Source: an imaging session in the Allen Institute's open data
# Familiar pictures keep VIP cells quiet in a running mouse, and each picture sets its own level

VIP interneurons in the visual cortex are best known for becoming active when a mouse runs. The mouse in this session ran for 85% of 75 minutes and covered about 1.1 km, yet most of her VIP cells stayed quiet, apart from brief bursts, for an hour while familiar pictures flashed on a screen. When the pictures stopped, all 18 recorded cells became more active. Their mean signal rose fivefold and stayed high for five minutes, although the mouse ran no faster. The same grey screen had given less than half as much activity before the pictures, so the state of the mouse or the circuit matters too.

The pictures seem to act as a brake, and the strength of the brake depends on the picture. Each one held the cells at a characteristic average level that lasted through the blank gaps between flashes. The cells therefore carried information about a picture that was no longer on the screen.

## The circuit and the experiment

VIP cells, named for the vasoactive intestinal peptide they make, are inhibitory neurons that mainly inhibit other inhibitory neurons. Their chief targets are somatostatin cells, which inhibit the dendrites of excitatory pyramidal cells. An active VIP cell can thus free pyramidal cells from inhibition. Somatostatin cells inhibit VIP cells in return, so the two form a seesaw. Earlier work shows that weak visual stimuli favour the VIP side and high contrast favours the somatostatin side (Millman and colleagues, eLife, 2020).

The 18 cells lay in one plane, 175 micrometres deep in the upper layers of primary visual cortex, in a female mouse of six and a half months. She had been trained to lick when a picture changed and had met these eight pictures in 54 earlier sessions. On this day she only watched, without reward. Each picture appeared for a quarter of a second, followed by half a second of grey, and repeated about 12 times before another replaced it. The hour held 356 changes and 180 omissions, in which a flash was left out. Five minutes of grey screen came before and after, and ten showings of a 30-second film ended the session.

Activity here means the rise in a cell's calcium-dependent fluorescence, as a percentage of its quiet level during the pictures, with the glow of the surrounding tissue removed. It is not a firing rate, and a nearly silent cell reads about 2%. Differences are given in percentage points. All measurements come from this one mouse, and the mechanisms are inferences, since no other cell type was recorded.

## The end of the pictures releases every cell

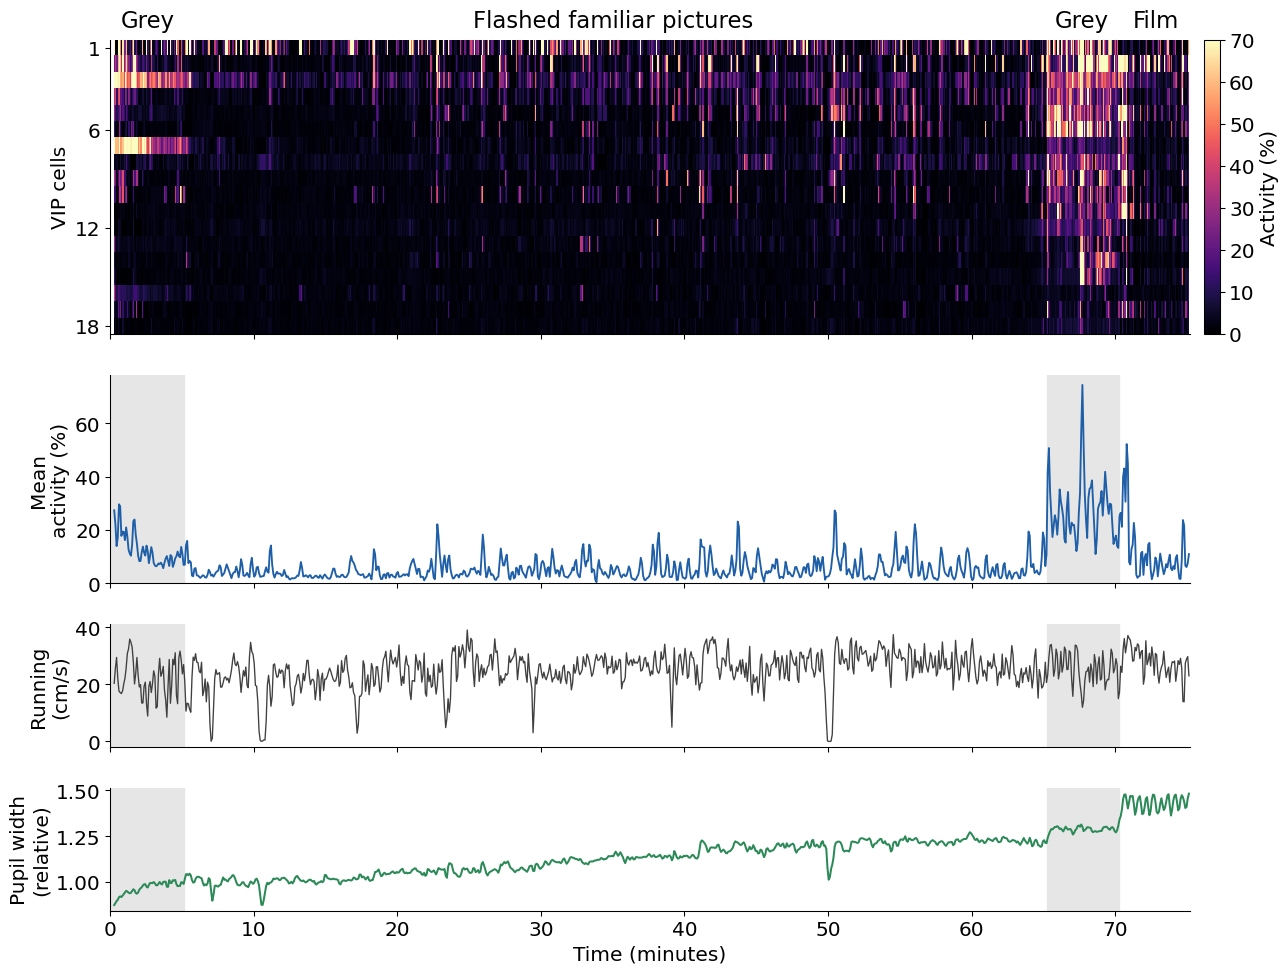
In the last five minutes of pictures the cells averaged 5.4%. On the grey screen that followed they averaged 27.7%, and they were still at 23% in its final minute. No five-minute stretch of pictures had exceeded 7%, although the population briefly passed 20% about 70 times in the hour, half of them at an omission. The release began with a surge from 6% to about 85% within two seconds of the last picture, while the mouse paused and just before she set off again.

Running and pupil size do not account for the step. The mouse ran at 24.6 cm/s before it and 25.5 cm/s after. Her pupil, an index of arousal, widened by 5%, but moments of running with matched pupil size gave the same contrast, 5.5% against 27.4%.

The brake could also be seen flash by flash. Activity turned downward about 65 milliseconds after a picture appeared. It fell reliably in 11 of the 18 cells and, averaged over pictures, rose in none. Such suppression by familiar pictures is known from mice performing the task, in which novel pictures excite VIP cells instead (Garrett and colleagues, eLife, 2020). No novel pictures were shown here, but the suppression needed neither licking nor reward. The probable route is that pictures excite pyramidal cells, these recruit somatostatin cells, and the somatostatin cells inhibit VIP cells.

A brake cannot be the whole story, because the two grey periods differed. The first gave a mean of 12.5%, much of it from a few cells, and had sunk to 8% before the pictures lowered it to about 5%. The median cell reached only 6% in that first period, against 23% in the second. The difference was just as clear in the nine cells whose resting brightness stayed steady, so drifting focus is an unlikely cause. The pupil grew by a third between the two periods, and a rising arousal drive may have been building behind the brake. The cells may also have been rebounding from an hour of inhibition. This session cannot separate the two.

## Each picture sets a level

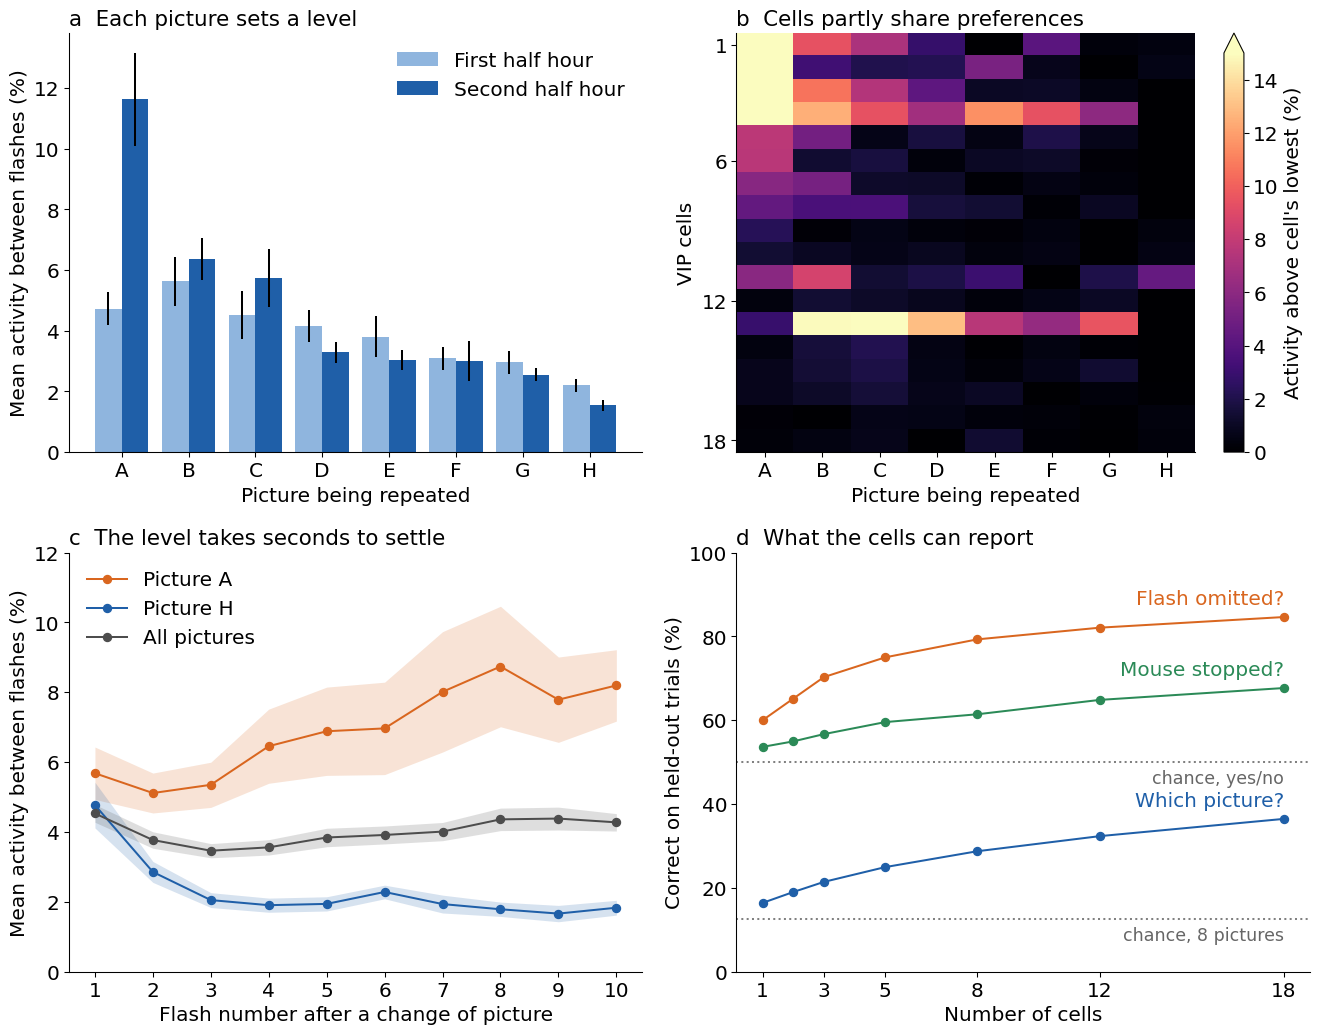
The cells' activity in the grey gaps depended on which picture was being repeated (panel a, where pictures are lettered by rank and error bars show standard errors). It averaged 8.0% under picture A and 1.9%, practically silence, under picture H. Sixteen of the 18 cells distinguished the pictures beyond what shuffled labels allowed, after allowance for speed, pupil, gaze and time. The mouse ran much the same under all eight, and during steady running alone the two extremes were 7.9% and 1.6%. These levels are averages over uneven activity. Bursts lifted the mean under A from a typical 5%, and the picture explained a quarter of the variation from one run of repeats to the next.

The cells partly agreed with one another (panel b). Ten were most active under picture A and ten were least active under picture H. Others had their own order: the most active cell of all reached 25% under picture C and only 6% under A. The population's profile across pictures was similar in the two half hours, with a correlation of 0.71. It was not fixed, however, because the level under picture A more than doubled.

Even picture A left the cells far below their level on the final grey screen. The simplest reading is that each picture recruits a different amount of local inhibition, depending perhaps on how much contrast it places in this patch of the visual field. That is a guess, as the pictures themselves were not available for comparison. Some pictures might instead supply slow excitation that partly offsets a common brake.

## A change of picture briefly tightens the brake

On task days a change of picture meant water for this mouse, but here it drew no population burst from her VIP cells, and she did not slow down. Mean activity dipped from 4.7% over the last three flashes of the old picture to 3.9% over the second to fourth flashes of the new one. Nearly all cells moved in that direction, although few did so reliably on their own and the most active cell supplied over a third of the dip. The population recovered by about the eighth flash, some five seconds after the change.

The level changed at unequal speeds (panel c). Picture H silenced the cells within three flashes, whereas activity under picture A built up over seven or eight. In the first gap after a change, the cells' pattern pointed to the old picture more often than to the new one, 29% against 16%. By the third gap the new picture led, 30% against 17%. Part of this lag must be the slow decay of calcium, so it is weak evidence for a memory in the circuit.

Adaptation would explain the dip. A fresh picture drives unadapted excitatory cells, which recruit more inhibition, and repetition then loosens the brake. The film suggests that repetition does not always work this way. VIP activity averaged 27% in its first two showings and 8% in the remaining eight, falling in 16 cells while the pupil stayed the same size. The early level was close to that on the preceding grey screen and may partly have carried over from it. One scene, however, drove the population to about 70% on the first showing and 117% on the second, but to only 14–18% on the last four. Moving scenes can evidently be accompanied by strong VIP activity, and the response to a scene can fade within minutes.

## The cells report a gap well, and a handful carry the picture

On stretches of the session held out for testing, one cell on average told an omitted flash from a shown one 60% of the time, where chance is 50% (panel d, for cells drawn at random). Five cells reached 75% and all 18 reached 85%. The same 18 cells told stopping from running only 68% of the time, and a change from a repeat only 56%, close to chance.

From a single grey gap, once the level had settled, one cell named the current picture 16% of the time, five cells 25% and all 18 cells 36%. Chance is 12.5%, and shuffled labels never exceeded 15%. Pooling the gaps of one run of repeats raised the score to 47%. Running, pupil, gaze and brain movement together gave 19%, and removing their influence left the cells at 35%.

The population's average level alone gave just 20%, so much of the picture information lies in which cells are held down. It was unevenly shared. The five most selective cells, chosen on separate stretches of the session, reached 34%, nearly as much as all 18, whereas the other 13 together reached 25%. This suggests that neighbouring VIP cells sample somewhat different sets of visually tuned inputs, while most of them share the relief of a long gap.

## A missing flash lets some cells escape before others

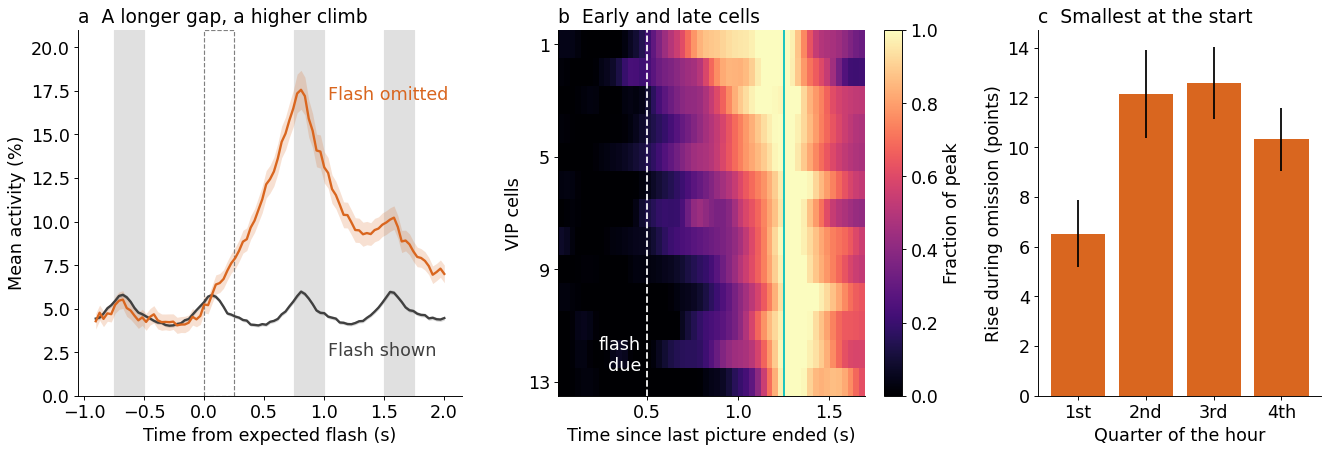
In an ordinary gap the population crept from about 4% to 5.8% before the next picture turned it back. When that picture was omitted, the climb continued to 17.6% and ended only when a picture returned (panel a, with flashes shaded). Sixteen cells rose on average, but a typical omission clearly recruited only three, and the most active cell supplied a third of the ramp. This ramp is a standard result, and the mouse's speed and pupil hardly changed with it.

The cells did not escape together (panel b). Among the 13 with the largest ramps, the earliest reached half its peak 0.65 seconds after the last picture ended and the latest at 1.13 seconds, a spread that slower calcium signals in the late cells may widen. The average order was reproducible between alternate omissions, with a correlation of 0.88. On a single omission, two responding cells kept to it about two times in three. Only four cells clearly began to rise within an ordinary half-second gap, and they were among the earlier ones. A late cell can thus look like a dedicated detector of omissions simply because ordinary gaps are too short for it.

Inhibition that wears off gradually, uncovering cells with different thresholds, would produce this order. It agrees with electrical recordings in which visual cortical firing ramps straight through the moment of an omitted picture (Nitzan and Buzsáki, Science Advances, 2025). A learned expectation is not excluded, because the gaps were never varied to test it.

Earlier work found that VIP omission responses do not specify the missing picture (Garrett and colleagues, bioRxiv, 2023, as summarised by Najafi and colleagues, iScience, 2025). Here the picture could be named on 23% of omissions, but it could be named on 21% just beforehand. The added rise alone gave 12%, which is chance. The population's information was inherited from the standing level. One cell was an exception, with a rise that ranged from 19 to 137 points depending on the picture.

The population's ramp did not habituate (panel c). It averaged 6.5 points in the first quarter of the hour and 10 to 13 afterwards, and it more than tripled in the nine cells of steady brightness. The pupil widened by 22% over the hour, which again hints at a growing drive behind the brake.

## Some restarts of running bring a burst

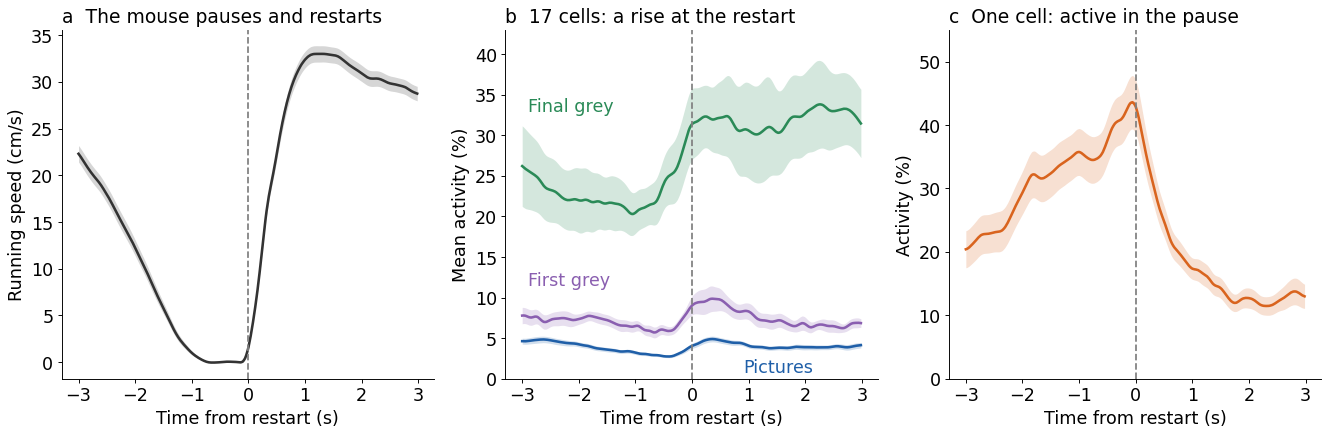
The mouse ran at a median of 29 cm/s and broke off 217 times for pauses that typically lasted 1.7 seconds. During the pictures, running as such made a small difference. Leaving aside one contrary cell, the population averaged 4.6% when she ran and 3.3% when she stood. Its omission ramp also tended to be larger during running, about 7 points against 4, though few omissions fell in a stop. Most stops were brief, so this may understate the contrast with true rest.

During the pictures, activity sagged in a pause and rose when the mouse set off again (panel b). The rise was half grown as the wheel began to turn, peaked 0.3 seconds later, and was subsiding by the time she reached full speed. It led the widening of the pupil by about half a second. Over the whole session, ten cells gave clear bursts more often at restarts than at other times, but each did so on only 4–16% of them. The smaller rise on a typical restart is probably in part the brain shifting in focus, because it was largest in the cells that also brightened as the focus drifted.

The rise measured about 2 points during the pictures, 4 on the first grey screen and 9 on the final one, where it persisted as the mouse ran on. The grey values rest on only 12 and 16 restarts. The eyes also moved at restarts, but a response to a shifting retinal image should have been weaker on a blank screen. A movement-related input, plausibly acetylcholine, may reach the cells throughout and produce more firing when they are less inhibited.

## One cell prefers the pauses

The most active cell during the pictures did the opposite (panel c). It averaged 13% when the mouse ran faster than 30 cm/s, 31% when she moved slowly and 28% in brief pauses. Its signal built up through a pause to about 45%, then fell to 12% within two seconds of the restart. The preference appeared on both grey screens, during the pictures and during the film, and it held across gaze directions.

This was not simply a cell for rest. In the few long stops, 75 seconds in all, it averaged only 15%. It seemed to favour interruptions within a bout of activity. It was also the cell with the largest omission ramp, and the one whose ramp depended on the picture.

VIP cells comprise several molecular types. One of them, which expresses reelin, is less active during running, and such differences go with the receptors that cells carry for acetylcholine (Bugeon and colleagues, Nature, 2022). This cell could belong to such a type, but its low activity in long stops fits poorly, and nothing recorded here identifies it.

## The same partners fluctuate together with and without pictures

On the final grey screen the cells rose and fell together. The mean correlation between pairs was 0.29, against zero for traces shifted in time, and 97% of pairs were positively correlated. Removing the contributions of running, pupil, gaze and brain movement left it at 0.28. During the pictures, fluctuations around each picture's own level had a mean correlation of 0.20.

Pairs that were closely coupled on grey tended to be coupled during the pictures, and to vary together from one omission to the next. The resemblance between these patterns was moderate, with correlations of 0.33 and 0.39, and both exceeded shuffles of cell identity. Cells with larger omission ramps also gained more on the grey screen, with a rank correlation of 0.66, though differences in how brightly cells report their firing may contribute.

An omission response may therefore be the first second of the activity that a blank screen sustains for minutes. A common input, or coupling among the VIP cells themselves, could organise both. If the known wiring applies, pyramidal dendrites in this patch of cortex were kept under inhibition while a familiar picture repeated, more firmly for some pictures than for others, and were freed when the visual input lapsed. Recording somatostatin cells under the same pictures would test this: they should rank the eight in roughly the reverse order.

